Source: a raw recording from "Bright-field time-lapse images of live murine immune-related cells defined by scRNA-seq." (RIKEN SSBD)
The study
Single live mouse cells were filmed, then isolated by an automated cell picker and profiled by single-cell RNA sequencing, which gave each cell its type. One set covers three cell lines (T cell, leukemia, hematopoietic progenitor); another covers primary blood CD4+ T, CD8+ T and B cells.

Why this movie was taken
It is one of many single-cell recordings pairing label-free images with a sequencing-defined type, and was not chosen for any event. This cell was assigned to the leukemia line; the three lines were apparently imaged as a mixture (inferred from the file name). No treatment, stimulus or control is recorded; medium, temperature and substrate are unknown. Imaging is greyscale bright field, one focal plane, Nikon Ti2-E, 20x objective. There is no reporter: brightness is optical contrast and depends on focus. 30 frames, 1 min apart, 0 to 29 min. The field is a 32 x 32 µm crop, enlarged 4x to 0.08 µm per pixel, with fixed contrast and no frames dropped or averaged. The crop appears to be re-centred on the cell, so travel across the dish cannot be read, and debris or neighbours may shift with it.

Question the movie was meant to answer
No specific question is recorded; what can be described is whether the cell's outline, size, internal texture or surface changes over 29 min, and when.

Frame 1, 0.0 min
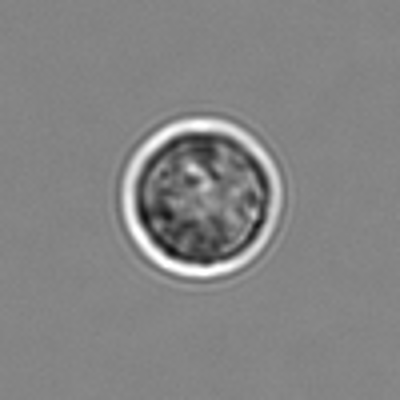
A single mouse leukemia-line cell is nearly spherical, the shape a suspension blood cell takes when cortical tension, generated by actin and myosin beneath the plasma membrane, rounds it evenly against its internal pressure. The outline here is nearly circular, about 10 to 11 µm across inside its bright refractive rim, with no lamellipodium, uropod or large bleb, so the cell is neither visibly spread nor polarised for crawling. Slight flattening and a tiny bump along the margin may be minor cortical irregularities. A round shape at one instant does not show that the cortex is quiet.

In leukemic blasts generally, a large nucleus fills much of the cell, leaving a thin shell of cytoplasm with mitochondria, vesicles and ribosomes. The mottled interior fits that crowded content, but without a label neither a nuclear border nor any organelle can be assigned, and the grains also depend on the focal plane. The sharp, continuous boundary and textured interior suggest an intact cell, probably alive; rounding alone does not show mitosis, and no chromosome plate is recognisable.

No stimulus is recorded, so the recording samples spontaneous behaviour before transcriptome profiling: whether the cortex stays taut or protrudes, whether volume holds, and whether the contents keep rearranging over 29 minutes.

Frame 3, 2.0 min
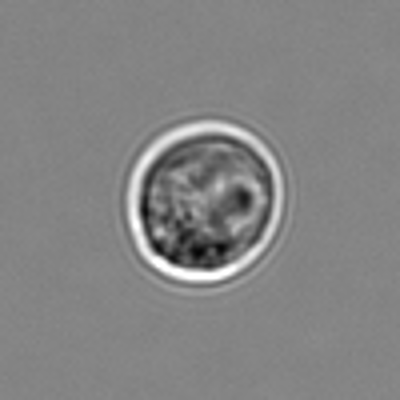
The cell is mechanically active: its cortex deforms and recovers within minutes. At 1 min the margin rises into a blunt peak beside a flattened shoulder, and by 2 min that peak has relaxed into a slightly oblique oval of about 11.2 by 10.3 µm. Uneven actomyosin tension, or a brief local push by actin, could do this with little volume change, since projected area stays within about 2% of its starting value. No sustained protrusion or crawling front has formed.

The contents shift as well. Coarse dark grains collect toward one side, already denser there at 1 min, while by 2 min the opposite half shows a smoother area holding one dark body about 1 to 2 µm across. Granular cytoplasm, probably mitochondria and vesicles, may be gathering beside an eccentric nucleus, making the dark body a possible nucleolus; a vacuole or inclusion is equally possible. Rolling of the unattached cell, or a focus change, could reveal the same asymmetry without organelle transport.

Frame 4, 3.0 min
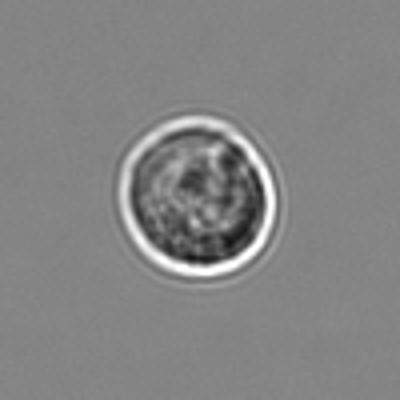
The cell reorganises its visible contents within a minute while keeping its size, so this is probably rotation or internal stirring rather than swelling or shrinkage. The coarse dark grains, earlier centred toward one flank, now extend around the adjoining margin to the opposite flank. The compact dark body is no longer recognisable in its former place; a more diffuse dark patch lies near the centre, with smaller dark spots beside the nearby membrane.

Because grains and dark body change together, rolling of a loosely attached cell is the simplest explanation, and it needs no motor-driven transport. Organelle movement or a different focal depth could add to it, and neither dark patch can be confidently matched to the earlier body, which weakens its reading as a nucleolus.

The cortex stays active but restrained: one side flattens, with a shallow kink near the new spots, probably from locally uneven actomyosin tension. No bleb or crawling front forms.

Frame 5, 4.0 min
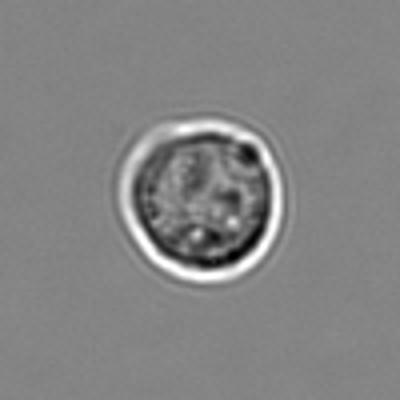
The cell pushes out a small part of its cortex: the side that had flattened and kinked by 3 min now bulges slightly, with a dense dark body about 1.5 µm across just beneath the membrane. Locally weakened cortex yielding to internal pressure, or a brief actin push, could produce this, and the dark body may be cytoplasm in the bulge or a vesicle. A neighbouring sector of the margin has become a broad, fainter band, possibly a shallow fold or bleb outside the focal plane. Overall diameter stays near 11 µm.

Inside, the two deeper dark patches and a pair of small bright granules keep roughly their former arrangement, so large-scale rolling is unlikely over this interval, although focus has probably shifted. The smoother central region around the patches, with grains nearer the periphery, would suit a nucleus with nucleoli, but this remains a guess without a visible nuclear border.

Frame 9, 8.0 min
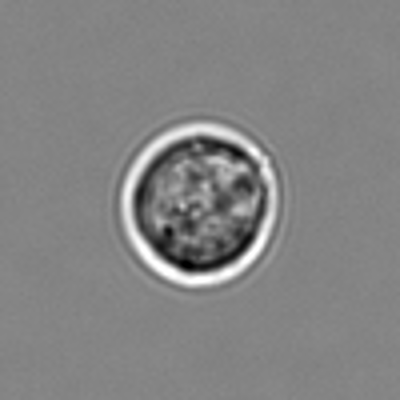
The cortex takes the small bulge back and rounds the cell up again, so this protrusion was transient. The bulge and its dark body persist at 5 min. At 6 min the whole margin turns angular, with several flattened sides and the dark body still under one corner, and by 7 to 8 min it is nearly circular, leaving only a small kink near the former bulge. In blebbing cells generally, actin and myosin reassemble under the bulging membrane and pull it in; a similar contraction, briefly uneven around the cell, probably explains this sequence. The cell looks largest at 6 min, about 11.9 by 10.6 µm, with a projected area roughly a tenth above its first-minutes value, and is back to 10.9 by 10.5 µm by 8 min. Brief flattening or a tilt would widen it this way; brief swelling cannot be excluded from one focal plane.

The interior also changes. The two deeper patches remain distinct at 5 min but blur at 6 min, and grains occupy the central region by 8 min, which weakens the nucleus-with-nucleoli reading. A bright arc about 3 to 4 µm long appears at 7 min, beside a dark body that may be the one from the bulge, and is only diffuse brightness at 8 min. It could be a membrane fold, a vacuole edge or a nuclear border passing through focus as the cell rolls.

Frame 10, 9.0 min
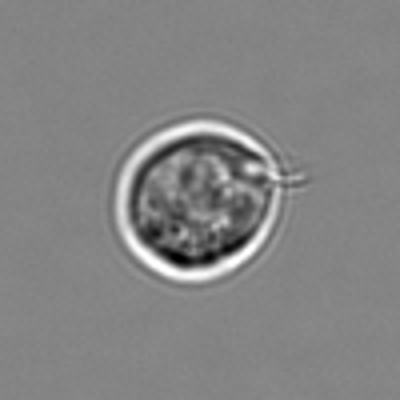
The cell now carries a thin process, emerging where the margin was kinked at 8 min and reaching about 2 to 3 µm beyond the rim. The body tapers toward its base, and a bright spot about 1 µm across lies just inside, so the cortex there is probably being pulled or pushed outward. An actin-bundled filopodium could do this; so could a membrane tether or retraction fibre drawn out as the cell shifts from an attachment point, since re-centring hides travel. A strand already present could also have rolled into focus. One slender process does not establish crawling polarity, and the body keeps its size, so little volume has moved.

Inside, a smoother central region about 4 to 5 µm across, partly edged by a bright arc, has reappeared, while grains crowd the side away from the process. This partly revives the nucleus reading, but rolling or a focal change could also expose it.

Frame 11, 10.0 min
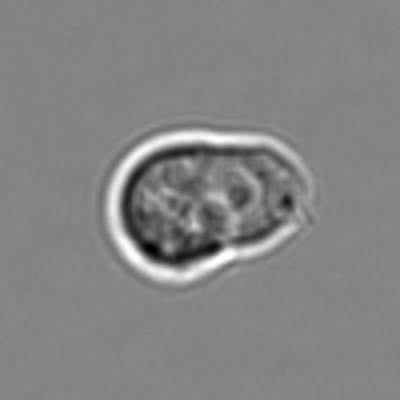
The cell breaks its round symmetry within a minute: cell body pushes out on the side that carried the thin process, forming a broad lobe about 7 µm wide joined to the larger body by a shallow waist. Its length inside the rim rises from about 11.5 to 14.5 µm while its width falls from about 10.2 to 9.5 µm, and its projected area grows by roughly 16%. A sphere stretched this far at constant volume should show about that much more area, so the cell is probably redistributing volume rather than swelling. Actomyosin contraction around the body and waist, driving cytoplasm into a weaker cortex, would suit this speed; actin polymerisation in the lobe could contribute.

The contents are now ordered along this axis, with coarse grains in the larger body and a smoother, arc-edged region holding a dark body at the waist and lobe. That strengthens the reading of a nucleus with a nucleolus, without proving it.

Only short strands remain at the lobe's tip. They could mark a protruding front or a trailing uropod, since re-centring hides travel. A waist alone does not indicate cytokinesis.

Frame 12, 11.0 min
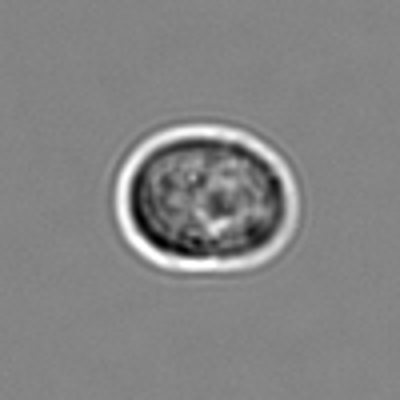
The cell takes its lobe back within a minute: the waist is gone and the outline is now a smooth oval about 12.5 by 9.6 µm inside the rim, down from roughly 14.5 µm long. Projected area falls by about a tenth, which is what shortening toward a sphere at constant volume would give, so cytoplasm has probably flowed back into the body rather than been lost. Renewed actomyosin tension across the lobe, together with relaxation at the waist, would even out the surface this quickly. Partial tipping of a still-lobed cell could also shorten its projection.

No strands remain visible at the former tip; they may have retracted, detached or left focus. The lobe therefore behaves as a transient shape change rather than stable front-rear polarity, and the loss of the waist argues against cytokinesis.

The contents lose their axial order. A dark patch about 2 µm across lies near the centre beside a bright wedge, but the arc that framed the smoother region is no longer clear. The patch could be the earlier presumed nucleolus carried back with the nucleus, though rolling or refocusing prevents a confident match.

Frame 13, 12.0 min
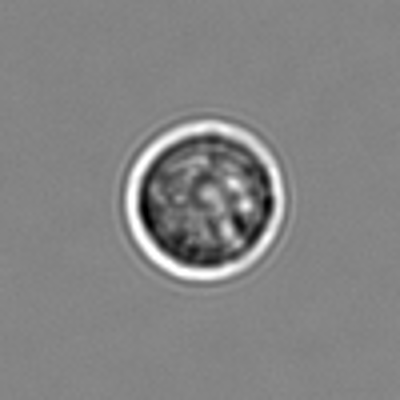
The cell completes its recovery from the lobed shape and is nearly round again, about 10.7 µm across inside the rim after being an oval of roughly 12.5 by 9.6 µm. Projected area falls by a further 8% or so, back to the value of the first minutes, as a cell of constant volume should when it shortens one axis and widens the other. An evenly tensioned actomyosin cortex would restore a sphere this way; an oval turning end-on could look similar, but its outline should then have stayed narrower. Only a small peak and a slight kink interrupt the margin, with no process or lobe visible. Lobe formation and rounding thus took about three minutes.

The contents have not settled with the outline. The central dark patch and bright wedge give way to a dark hook around a lighter core, and bright granules about 1 µm across line up along one flank beside a dark, rod-like body. These could be vesicles or granular cytoplasm bordering the nucleus. Because focus can reverse their contrast, the hook may be the earlier patch at another depth, leaving its reading as a nucleolus unresolved.

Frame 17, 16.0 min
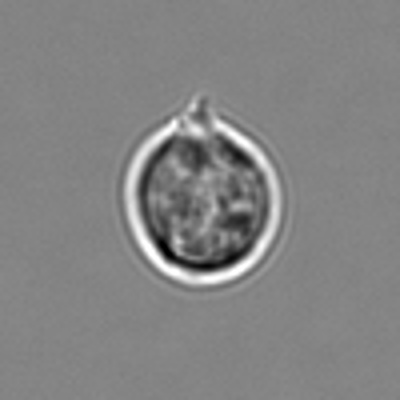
The cell stays rounded for about three minutes, then puts out a second focal protrusion. It is smooth at 13 min and slightly angular at 14 min, when a blunt peak stands where the process later emerges. At 15 min a dense body about 1.5 µm across lies under a nearby flattened margin. By 16 min a ragged process reaches roughly 2 to 3 µm beyond a tapered shoulder, and a more diffuse dark patch lies just inside its base in place of the dense body.

The process has a broad base, about 3 µm wide, that interrupts the refractive rim. This suggests a folded or ruffled patch of membrane, perhaps driven by local actin assembly, more than a single filopodium. A trailing, uropod-like tip or an adhesion under tension would also taper the body. If the patch is the earlier dark body, turned by about 30°, that body may have been the same protrusion seen end-on before the cell rolled; a vesicle or inclusion is also possible.

The main body remains about 10 to 11 µm across, so little volume has moved. The interior changes every minute, leaving the nucleus unplaced. This recurrence suggests intermittent cortical activity, though rolling prevents showing that the same site is reused.

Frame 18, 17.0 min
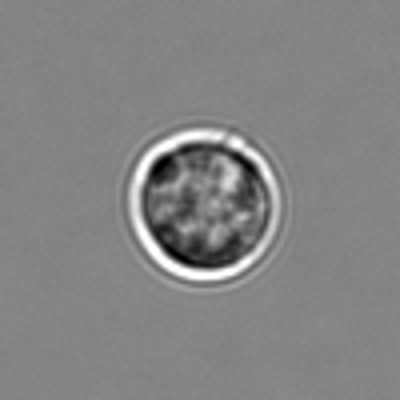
The cell loses its second process within a minute and rounds up again: the ragged tip and tapered shoulder are gone, and the refractive rim closes into a near circle about 10 µm across inside. A small notch with a bright spot remains in the rim, roughly 2 µm along the margin from where the process stood. It could be the last fold of membrane being drawn in, so actomyosin contraction beneath a collapsing ruffle is a likely cause. The process could also have rolled above or below the focal plane, leaving only its base visible at the notch.

The projected outline is about a tenth smaller than at 16 min, more than losing the taper alone explains. A cell that has become taller, or a focus shift, could account for the rest, so shrinkage is not shown.

The bright bar and dark rod along one flank are no longer recognisable, and a dark patch about 2 µm wide lies under the membrane on the opposite flank. Such wholesale change favours some rolling or refocusing. Like the lobe, this protrusion did not establish lasting polarity.

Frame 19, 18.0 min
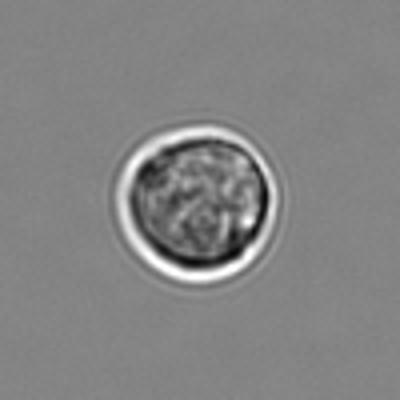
The cell finishes absorbing the fold at the former notch, whose bright spot is gone as that part of the margin becomes smooth, and it relaxes from a near circle into a slightly broader oval. The inside of the rim widens from about 10 to 11 µm along one axis, mostly toward the flank with the dark patch, where the membrane now makes a low shoulder. A locally softer cortex yielding to internal pressure could do this. Projected area appears about a tenth larger, but flattening or a focus shift could explain that, so swelling is not shown.

A new shallow kink has formed on the flank opposite the shoulder, near a bright granule just under 1 µm across, perhaps a vesicle or lipid droplet.

The dark patch, fainter now, and a bright spot at the granule's site were both present at 17 min in similar positions. These two landmarks argue against large-scale rolling over this minute and favour real deformation of the outline. The rest of the texture does not match, however, so partial rolling or refocusing remains possible and the nucleus stays unplaced.

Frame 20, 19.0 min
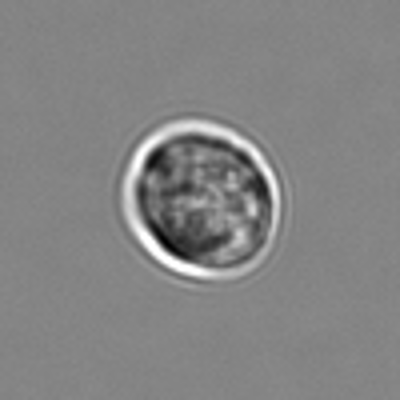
The cell pushes its cortex outward where the shallow kink lay at 18 min. That margin is now a smooth, broad bulge, and the body has become an oblique oval of roughly 12 by 10 µm inside the rim. The dark patch under the opposite flank and a dark streak nearer the centre keep similar places, so this is probably real deformation rather than wholesale rolling.

Paler, less granular cytoplasm fills the bulge, and a dark curved band runs inward from the margin along its base. Fluid cytoplasm pushed by internal pressure into a weakened cortex would explain both, with the band possibly the old cortical line or the edge of crowded organelles. A low bleb therefore seems likelier than an actin-driven ruffle, though the fainter rim there could also mean that part lies at another depth.

The bright granule is no longer a distinct point; elongated bright patches lie nearby, but none can be matched to it. A slight dent on an adjoining flank suggests that cortical tension remains uneven.

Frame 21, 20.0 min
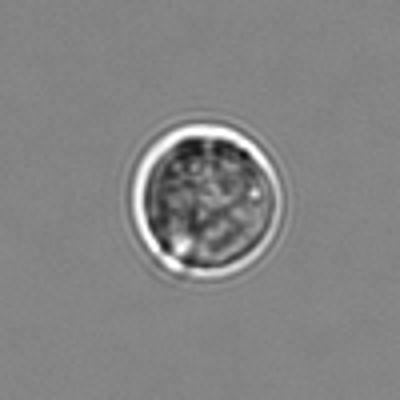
The cell withdraws its low bulge within a minute and rounds up to about 10.5 µm inside the rim, from an oval of roughly 12 by 10 µm. Its short axis widens slightly as the long one shortens, suggesting that cytoplasm was redistributed; the slightly smaller projected area could reflect a change in height or focus. In blebs generally, actomyosin reassembles beneath the membrane and pulls it back in about this time, so the bleb reading remains plausible, though end-on tipping of the oval could contribute.

Where the bulge stood, the contents stay comparatively pale, but the dark band along its base is no longer clear. Dark material instead lies under an adjoining margin, split by a thin pale line, so some rolling or refocusing probably accompanied the retraction.

A new break in the rim sits beside a bright patch about 1.5 µm across. It resembles the notch at 17 min and may be a small membrane fold; a vesicle near the membrane could also explain the patch.

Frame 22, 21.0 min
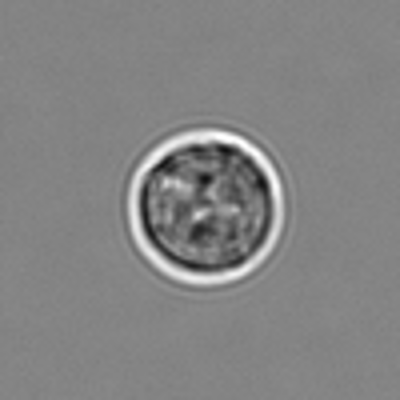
The cell settles into its most even rounding since the low bulge: the rim break beside the bright patch has closed, and the refractive rim is now almost uniform around a near circle still about 10.4 µm across inside. The small fold suspected at 20 min has therefore probably been drawn in by cortical tension, as at the earlier notch, though it could have rolled out of focus. Its diameter holds, so volume has probably changed little. One faint corner and an adjoining flattened side suggest that tension is not perfectly even.

The contents lose their earlier asymmetry. The pale area left by the bulge and the peripheral bright granule are no longer distinct, and a dark spot about 1 µm across and a broader dark patch now lie on either side of short bright bars near the centre. Cytoplasm may have remixed after the bulge was withdrawn, but so complete a change within a minute favours rolling or a focal shift. Paired dark bodies could be nucleoli, yet no nuclear border supports that.

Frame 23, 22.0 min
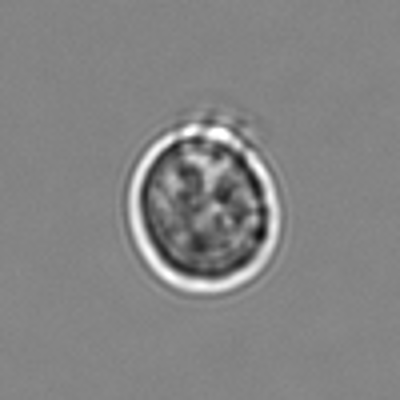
The cell breaks its round symmetry again, tapering into an oblique oval about 11.5 by 10 µm inside the rim and raising faint, ragged material 1 to 2 µm beyond its narrower pole. There the refractive rim splits into two bright beads, suggesting folded membrane, probably a small ruffle pushed by local actin assembly. A membrane tether or a tip under adhesive tension could also taper the body. Projected area changes little, so volume has probably been redistributed by uneven cortical tension; one flank beside the pole is flattened.

Paler material now forks inward from this pole between two dark patches, perhaps fluid cytoplasm between crowded organelles. A third patch toward the opposite pole lies close to its 21 min position, but the rest of the texture differs, so some rolling or refocusing remains likely.

After the processes at 9 and 16 min, this supports recurrent, intermittent surface activity, though neither a fixed site nor a regular rhythm is established.

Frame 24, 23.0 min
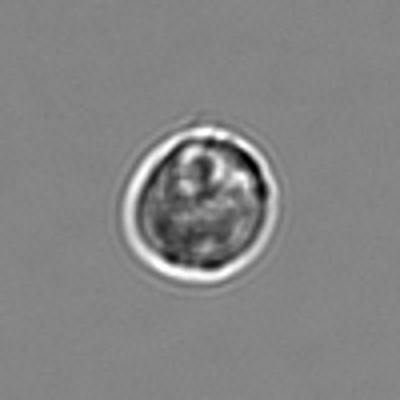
The cell draws its third process back in: almost all the ragged material beyond the pole is gone, leaving a faint wisp, and the two bright beads in the rim have nearly merged across a small notch. Membrane folds are probably being absorbed as cortical tension recovers, though some could have left focus. The body shortens to about 11 by 10 µm without clearly widening, and its projected area drops only about 5%, close to what rounding at constant volume would give, so a loss of volume is not shown. Tension probably remains uneven, because several sides are flattened and the flank beside the pole ends in a low corner above a dark subcortical crescent.

Beneath the former pole, a dark hook about 2 µm long now stands out between bright arcs. One of the patches flanking the pale fork was already hook-shaped at 22 min, so this may be the same structure, turned by some 30° with the contents and brought into sharper focus. A vacuole edge, newly internalised membrane or a nuclear fold could produce it; a resemblance to the 12 min hook does not establish identity.

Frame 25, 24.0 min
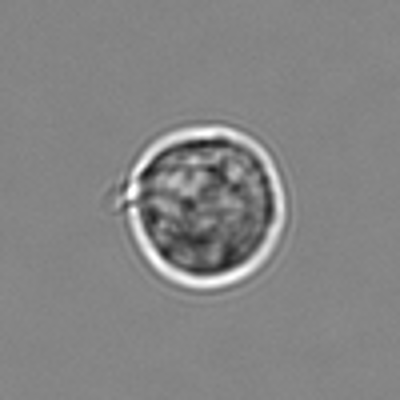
The cell again shows a ragged process, about a quarter turn around the margin from the pole where the last one shrank to a wisp at 23 min. Short strands fan out 1 to 2 µm beyond a break in the rim, beside a bright bead about 1 µm across. The low corner and its adjoining dark subcortical crescent seem to have shifted the same way, though by a somewhat smaller angle. In-plane turning of the whole cell could therefore have carried the old pole here, while local actin assembly or refocusing made its folded membrane prominent again; the retraction at 23 min would then have been incomplete. Neither the rest of the margin nor the contents match a simple turn convincingly, however, so a fresh ruffle at a new site is as likely, and a persistent surface patch is only a possibility.

The body is nearly round, about 11 by 10.8 µm, with only a slight taper, so little cytoplasm has entered the process. Its projected area is about 8% larger than a minute ago, which flattening or refocusing could explain. The dark hook is lost among finer grains and a central dark spot under 1 µm wide, which internal stirring or another focal depth could cause.

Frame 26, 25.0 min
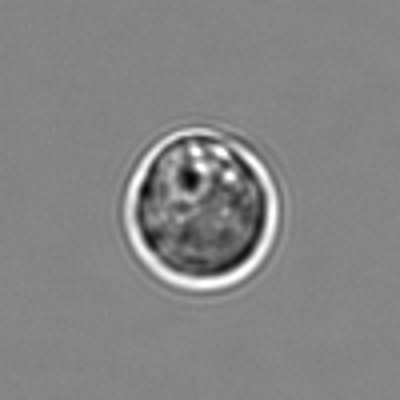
The cell no longer shows its ragged process in profile: the rim has closed smoothly where the strands and bright bead stood. Actomyosin tension may have drawn the folds in. Alternatively, the cell rolled and carried the patch over its upper or lower face, where folded membrane would be seen against the body. Four bright granules, each about 1 µm across, now cluster beneath a thinner, partly broken stretch of margin about a quarter turn away. They could be those folds, or vesicles or lipid droplets brought into focus, so loss of the process is not proved.

The body narrows gently toward this cluster, about 11 by 10 µm inside the rim with similar projected area, again indicating little volume change.

A dense dark body about 1.5 µm across, with a pale surround, lies beside the granules, while the opposite half is smoother and finely textured. If that half holds the nucleus, the body is more likely a vacuole or inclusion than a nucleolus, but no nuclear border settles it.

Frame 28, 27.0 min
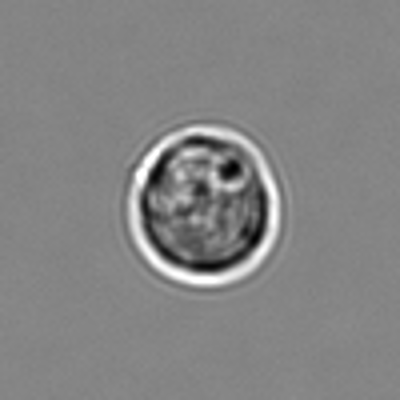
The cell opens a broad, soft protrusion at 26 min and closes it within the next minute. The refractive rim fades over about 3 to 4 µm, beside the earlier bright granules, and faint, blunt material replaces it as the body lengthens to about 11.5 by 9.4 µm. This makes the membrane-fold reading of those granules more likely. A ruffle or low bleb, partly outside the focal plane, would fit, with local actin assembly or internal pressure driving it. By 27 min the rim is continuous and the body rounder, about 10.8 by 10 µm, so cortical tension has probably recovered without much volume change.

A dense dark body nearly 2 µm across, with a pale surround, now lies beneath the closed site. It could be a vacuole that took up fluid as the ruffle closed, but it resembles the 25 min body, which predates the protrusion. A small bead in the rim lies about a quarter turn away; rotation in the plane would carry it and the dark bodies in opposite directions, so it may be a fresh fold.

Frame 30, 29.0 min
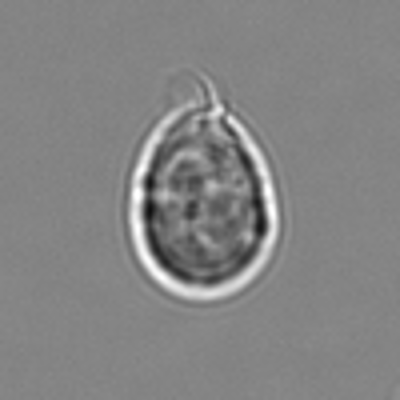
The cell ends the recording in its clearest polarised shape since the 10 min lobe, drawn into a teardrop with a process at its narrow pole. At 28 min ragged material emerges close to the 27 min rim bead, which fits a membrane fold that has grown, though nearness alone does not prove they are the same. The margin already narrows locally to a corner there, while the body as a whole stays rounded at about 10.9 by 10.1 µm. By 29 min the body has lengthened to about 13.5 by 9.7 µm inside the rim, and a curved strand 3 to 4 µm long edges a faint, thin flap. The process and a short local taper therefore precede the elongation. Local actin assembly probably raises a membrane sheet, then actomyosin squeezing or adhesive tension draws the body toward it; either a leading ruffle or a trailing tip fits, because re-centring hides travel.

Projected area rises about 15 to 20%, most of which elongation at constant volume would give, so swelling is not shown.

The process shifts between 50° and 60° around the margin, so turning or relocation is likely. The dense dark body becomes diffuse, then indistinct, while an inner arc reappears, possibly a nuclear edge. Earlier protrusions were withdrawn; this one's fate is unrecorded.

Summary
This leukemia-line cell behaves as a pressurised sphere whose cortex repeatedly gives way and recovers. It begins nearly round, about 10 to 11 µm across, and raises a small bulge at 4 min that is gone by 8 min, looking about a tenth larger in between. A thin process at 9 min precedes a broad lobe at 10 min, and the cell is nearly round again by 12 min. Ragged processes follow at 16, 22, 24 and 28 min, with broader, softer protrusions at 19 and 26 min. Most disappear from profile within one to three minutes, although rolling may hide some. At 29 min the cell is a teardrop about 13.5 by 9.7 µm, still carrying a process.

In blood cells generally, actin assembly pushes membrane outward, while actomyosin tension rounds the cell and, when uneven, lets pressure drive blebs, which typically retract in 1 to 2 min (PMC4632591). Both probably act here, but neither is labelled. The contents change almost every minute through some mixture of rolling, focus change and internal movement; they stay recognisably in place only over a few intervals, clearest from 3 to 6 min. No division, sustained swelling or death is visible.

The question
The movie answers the descriptive question partly. Outline and surface clearly change: compare the round cell at 0 and 17 min with the thin process at 9 min, the lobe at 10 min, the ragged pole at 22 min and the teardrop at 29 min. Size shows no sustained trend. Projected area varies by about a tenth either way while the cell is roundish and rises by 15 to 20% at 10 and 29 min. Elongation at constant volume accounts for most or all of those two rises, and for the fall as the lobe rounds up; flattening, tilt or focus could explain the smaller swings, because one focal plane cannot measure volume. Internal texture changes throughout, but its cause is mostly unresolved because rolling, refocusing and organelle movement look alike. Crawling cannot be judged after re-centring, and nothing here tests the leukemia assignment or links shape to gene expression. Roundness is not typical of the line: of three other leukemia cells from the same set, two keep a dark knob at one end and ragged margins at the other for much of the recording, and the third is ragged in most frames. A progenitor-line cell also rounds up and shows small rim beads, so this behaviour does not identify the type.

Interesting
1. The process can precede elongation of the body (9 then 10 min; 28 then 29 min), although a short local taper accompanies it from the start, and the processes at 16, 22 and 24 min are followed by rounding instead. An adhesion or actin-rich tip might sometimes organise contraction. Confidence is low, with two cases in five at one-minute sampling. Film F-actin and myosin II every few seconds, with and without Arp2/3 or myosin inhibitors, on adhesive and non-adhesive surfaces; in T cells, reducing Arp3 lowers cortical tension and replaces lamellipodia with blebs (PMC7028084).

2. One folded membrane patch may persist while the cell turns: at 24 min the process, a low corner and a dark crescent all lie further round in the same direction. This could be a uropod-like cap, hence hidden polarity in a round cell, and the lasting poles of other leukemia cells make that plausible. Confidence is low, because the rest of the margin and contents do not match a simple turn. Track a membrane dye, a uropod marker such as ezrin-radixin-moesin proteins (enriched in T cell uropods, PMC3619129) and a nuclear dye in 3D.

3. Protrusions recur every few minutes, without an established rhythm. An excitable cortex cycling through Rho-GTPase activity is possible. Recurrence is fairly certain, the mechanism speculative. Record many cells for hours with a RhoA or Rac sensor, alongside the other two lines.

